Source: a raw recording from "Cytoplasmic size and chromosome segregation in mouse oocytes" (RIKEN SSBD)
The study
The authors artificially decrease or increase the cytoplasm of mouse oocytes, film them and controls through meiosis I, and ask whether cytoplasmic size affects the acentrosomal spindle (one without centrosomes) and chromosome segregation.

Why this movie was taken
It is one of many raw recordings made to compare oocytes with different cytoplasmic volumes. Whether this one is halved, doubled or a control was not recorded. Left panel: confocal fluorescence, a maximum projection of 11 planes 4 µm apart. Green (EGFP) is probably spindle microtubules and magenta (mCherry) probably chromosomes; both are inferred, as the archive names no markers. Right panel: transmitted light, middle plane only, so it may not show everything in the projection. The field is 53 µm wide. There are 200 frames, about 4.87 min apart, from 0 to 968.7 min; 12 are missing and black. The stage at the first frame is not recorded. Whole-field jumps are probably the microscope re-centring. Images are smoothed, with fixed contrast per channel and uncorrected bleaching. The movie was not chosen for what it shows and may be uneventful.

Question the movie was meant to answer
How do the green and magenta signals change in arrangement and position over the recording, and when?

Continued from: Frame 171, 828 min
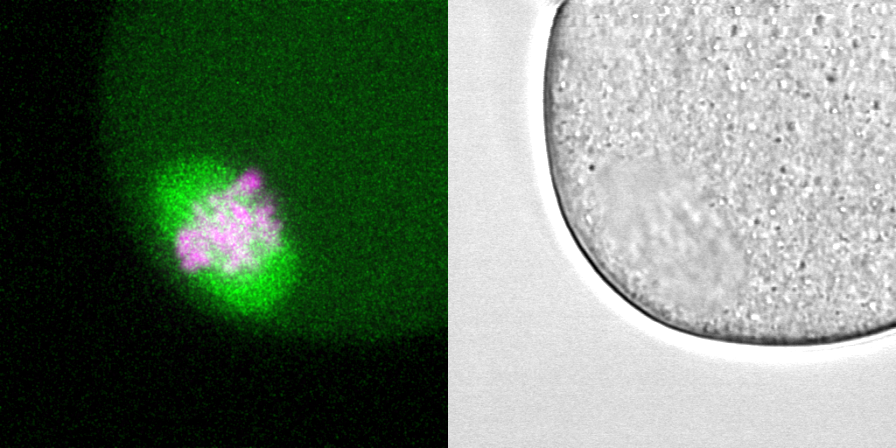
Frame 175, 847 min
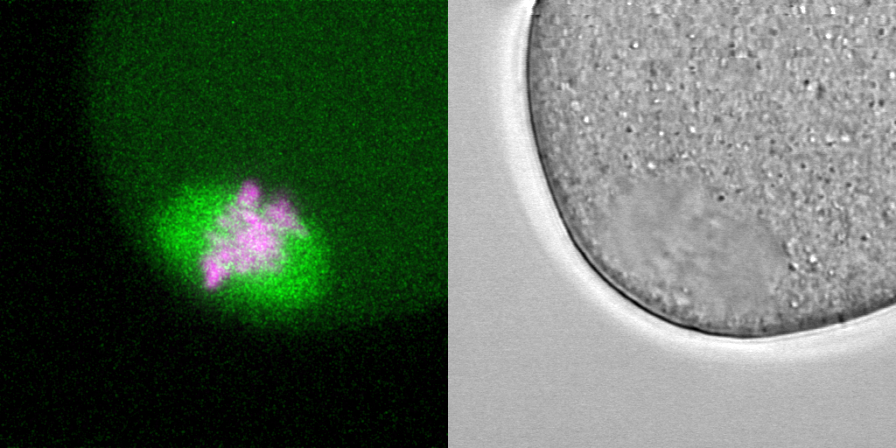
The oocyte is still holding its homologs together in metaphase I, nearly 14 hours after envelope breakdown, while its spindle keeps rocking. The axis swings by about 20-25° before 832 min, partly reverses at 842 min and swings back by 847 min, still about 22 µm long. The cortical flanks tilt in the same overall direction, so rolling of the whole cell probably contributes again. The spindle stays beside the cortex, with no polar body.

Two bodies stand out again at the plate's interior-facing end from 832 min, about 4-5 µm apart along the spindle axis, and one protrudes at the cortex-facing end. The single interior-facing body at 828 min was therefore probably partly a matter of viewing angle rather than lasting realignment. The pair may be bivalents lying toward opposite poles; no thread shows them to be homologs of one bivalent.

Gaps opening within the plate at 842 min largely close by 847 min, which fits tilt or local chromosome movements. Chromatin still bridges the spindle equator, arguing against anaphase.

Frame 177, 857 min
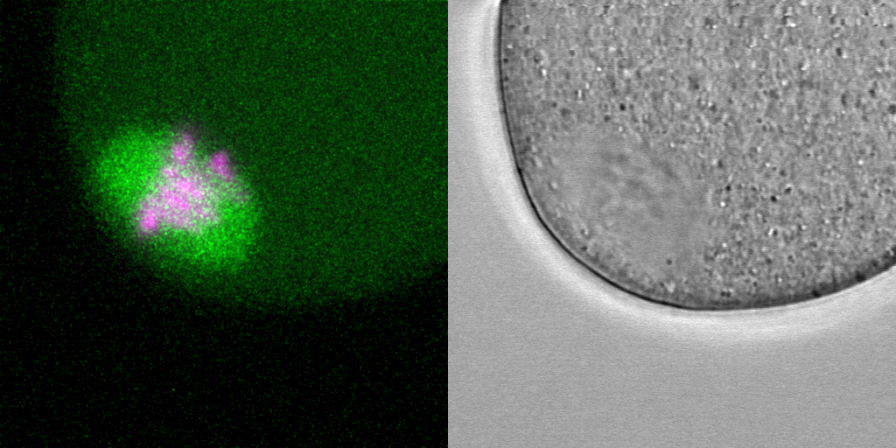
The oocyte remains in metaphase I, about 14 hours after envelope breakdown, and keeps rocking without moving toward anaphase. The spindle axis swings by about 10° by 852 min, then about 25° back past its earlier tilt by 857 min, still about 21-22 µm long. The plate turns the same way each time, by roughly 25-30°, and the cortical flanks shift slightly, so cell rolling may contribute again. At 852 min, streaks along the spindle axis fit bivalents under tension; their mottled replacement at 857 min fits tilt or a shifted focal level.

The two bodies at the plate's interior-facing end persist through both swings, about 4-5 µm apart, so they probably reflect real misalignment rather than one viewing angle. By 857 min one looks more detached, at the margin of the dense microtubules. Its kinetochore attachments may be weak or unbalanced, but attachment cannot be seen. The cortex-facing body also persists. Chromatin still spans the equator, with no polar body.

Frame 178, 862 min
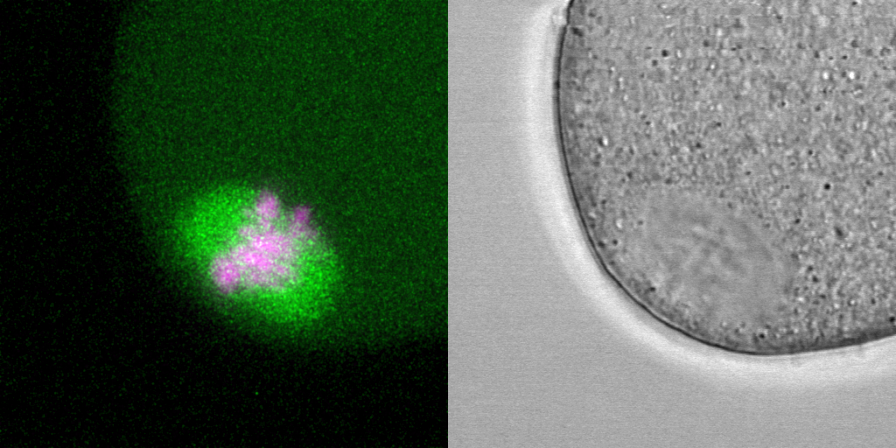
The oocyte remains in metaphase I, and its rocking pauses: the spindle keeps nearly the same axis and 21-22 µm length. All three outlying chromosome bodies shift together with the plate, largely with the cell outline, and the cortex-facing body stays roughly 4 µm from the surface, so this is mainly recentring, not spindle migration.

The two interior-facing bodies remain about 4-5 µm apart, which supports lasting misalignment. The one that looked more detached at 857 min is now dimmer, with faint chromatin signal extending back toward the plate. That weakens the reading of progressive detachment; a bivalent turning, a change in depth or overlap could each explain it. The other changes from two lobes to one rounder body, and the cortex-facing body broadens. Edge bivalents are probably still being reoriented by unequal kinetochore pulls and pushes on their arms.

Chromatin remains continuous across the equator, so homologs show no coordinated separation, and no polar body forms.

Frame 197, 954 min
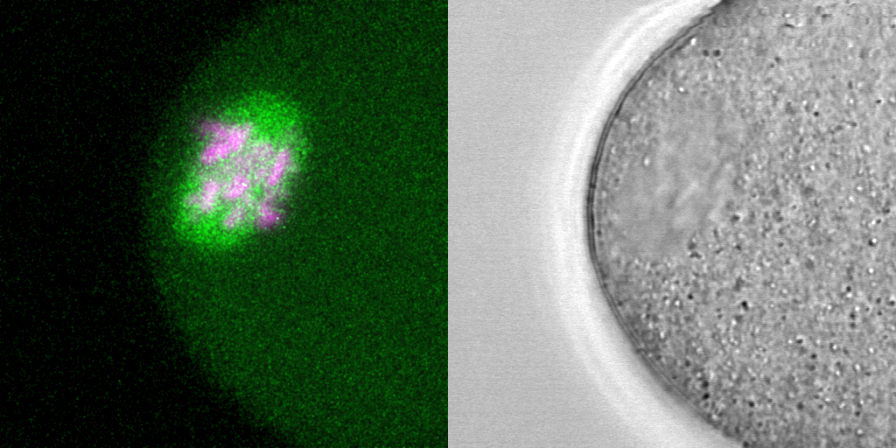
The oocyte is still in meiosis I about 15.5 hours after envelope breakdown, without a polar body, but its chromosomes are less tightly gathered at the equator. Through 910 min they keep a plate roughly 7-8 µm thick, with edge bodies still changing arrangement. The chromosomes then spread along the axis, from about 9 µm in all at 910 min to 10 µm at 930-940 min and 11 µm at 954 min, as distinct bodies within a spindle that stays about 21 µm long.

The spindle swings by roughly 80° between 905 and 954 min, the largest turn in a while, as the conical cortex beside it becomes rounded. Rolling of the cell therefore probably contributes, and an oblique view would broaden the plate. At 939 min, however, streaks along the axis and the unchanged spindle length suggest a nearly side-on view, so bivalents may really be stretched or partly dispersed.

Very early homolog separation is possible, but the bodies are scattered rather than sorted into two polar sets, so anaphase is not established. A misaligned body persists at the interior-facing edge, and the spindle stays beside the cortex.

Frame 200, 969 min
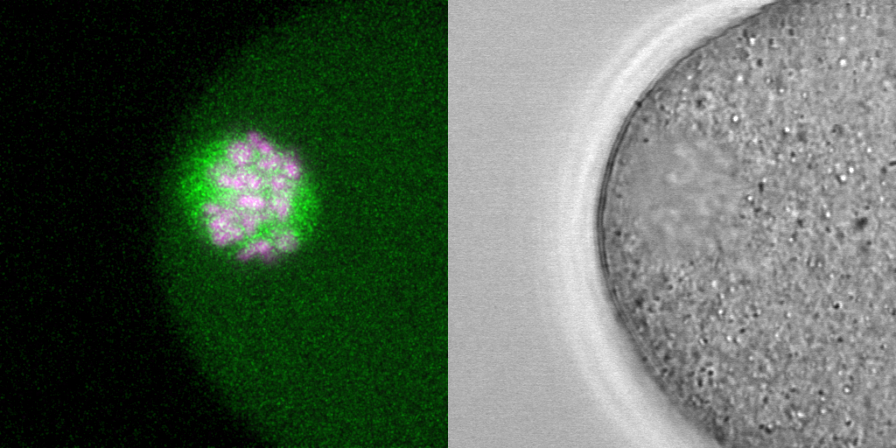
The oocyte ends the recording still in meiosis I, nearly 16 hours after envelope breakdown, with its spindle tipping toward the viewing axis. The spindle outline shortens from about 20 µm to a nearly round 14-15 µm by 964 min, while the chromosomes open into a field of separate bodies. Transmitted-light streaks become mottled and the cortical outline changes too, so cell rolling probably contributes again.

By 969 min, microtubules free of chromosomes flank the field on its cortex-facing and interior-facing sides, suggesting an oblique plate about 15 µm long, with one pole now toward the cortex. As at 424-443 min, this favours tilt over spindle collapse, and suggests that some of the scatter at 954 min was also tilt, though real loosening cannot be excluded.

The outlying body stays at the spindle margin through 964 min; by 969 min two bodies lie there, so alignment remains incomplete. No paired homolog sets or polar body form. Persistent checkpoint activity could explain this delay, but so could imaging stress or poor maturation.

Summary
This mouse oocyte resumes meiosis, builds a spindle without centrosomes and then stays in meiosis I until the recording ends. A microtubule-organizing focus strengthens beside an off-centre germinal vesicle by 10 min, and the nucleus breaks down between 19 and 29 min, when the nucleolus shrinks away and the cytoplasmic marker enters. Presumed microtubules surround the condensing chromosomes by 39-44 min and form a compact ball by 63-83 min, with chromosomes around its outside. The ball elongates into a bipolar spindle mostly between 151 and 175 min. By 219-224 min the chromosomes form a band about 7 µm thick, probably through kinetochore pulling and pushing on chromosome arms.

The chromosomes also travel. They start about 8 µm from the cortex, lie 20-23 µm deep, near the cell centre, from about 78 to 166 min, and return to 15 µm by 200-209 min as the spindle forms, then drift to about 11 µm by 380 min and 10 µm by 657 min.

For the next 12 hours after alignment the spindle mostly measures 20-22 µm in side view and turns repeatedly, while edge chromosomes shift in and out of alignment. Rounder views near 365-443, 526, 803-808 and 964-969 min are probably plates seen obliquely or end-on. No homolog separation or polar body appears. Checkpoint activity, imaging stress or poor maturation could explain the delay.

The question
Largely answered for arrangement and position. Presumed microtubules go from a focus (0-10 min) to a cloud (39-44), a ball (63-151) and a bipolar spindle (from 166-175). Presumed chromosomes go from chromatin around the nucleolus to clumps, a probable shell around the ball, then a plate by 224 min. Both signals move inward between 44 and 78 min and outward from 166 min, although only distances in projection are known. Later, both mainly turn together beside the cortex, as between 263 and 326 min and between 905 and 954 min.

Late loosening (939-969 min) is ambiguous, because projection confounds tilt with dispersal. Anaphase is not seen, so segregation accuracy cannot be judged. The cell, about 57-61 µm across, is smaller than another oocyte of this dataset at about 70 µm, which fits reduced cytoplasm; but with marker identities inferred and the treatment unknown, this movie alone cannot show an effect of cytoplasmic size.

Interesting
1. Edge chromosomes remain unsettled for hours, with outlying bodies persisting from 832 min through 862 min and one or two still present at 969 min. In bisected mouse oocytes a single bivalent can keep the checkpoint active (PMC3220673), so unstable attachments might do so here. Misalignment is fairly certain, but its link to the delay is speculative. Test: track kinetochores and Mad2 in 3D, then inhibit Mps1 and see whether anaphase follows.

2. The chromosomes first move to the cell centre, then the spindle goes back toward the cortex. Other work describes both a nonspecific actin-based centring that persists in meiosis I (PMC7054987) and formin-2-dependent migration outward (PMC6959240). The movement is clear; the mechanisms are guesses. The cortex bulges over the chromosomes at 34-39 min, just before they move in, and might contribute. Test: 3D tracking in oocytes with central and peripheral nuclei, with and without Fmn2 or ROCK activity.

3. The spindle axis repeatedly reverses direction, often with the cortical outline. Whole-cell rolling probably contributes, perhaps alongside actin-driven turning; confidence is moderate for rolling and low for actin. Test: track surface and cytoplasmic landmarks in 3D, immobilize the oocyte, and compare with actin disruption.

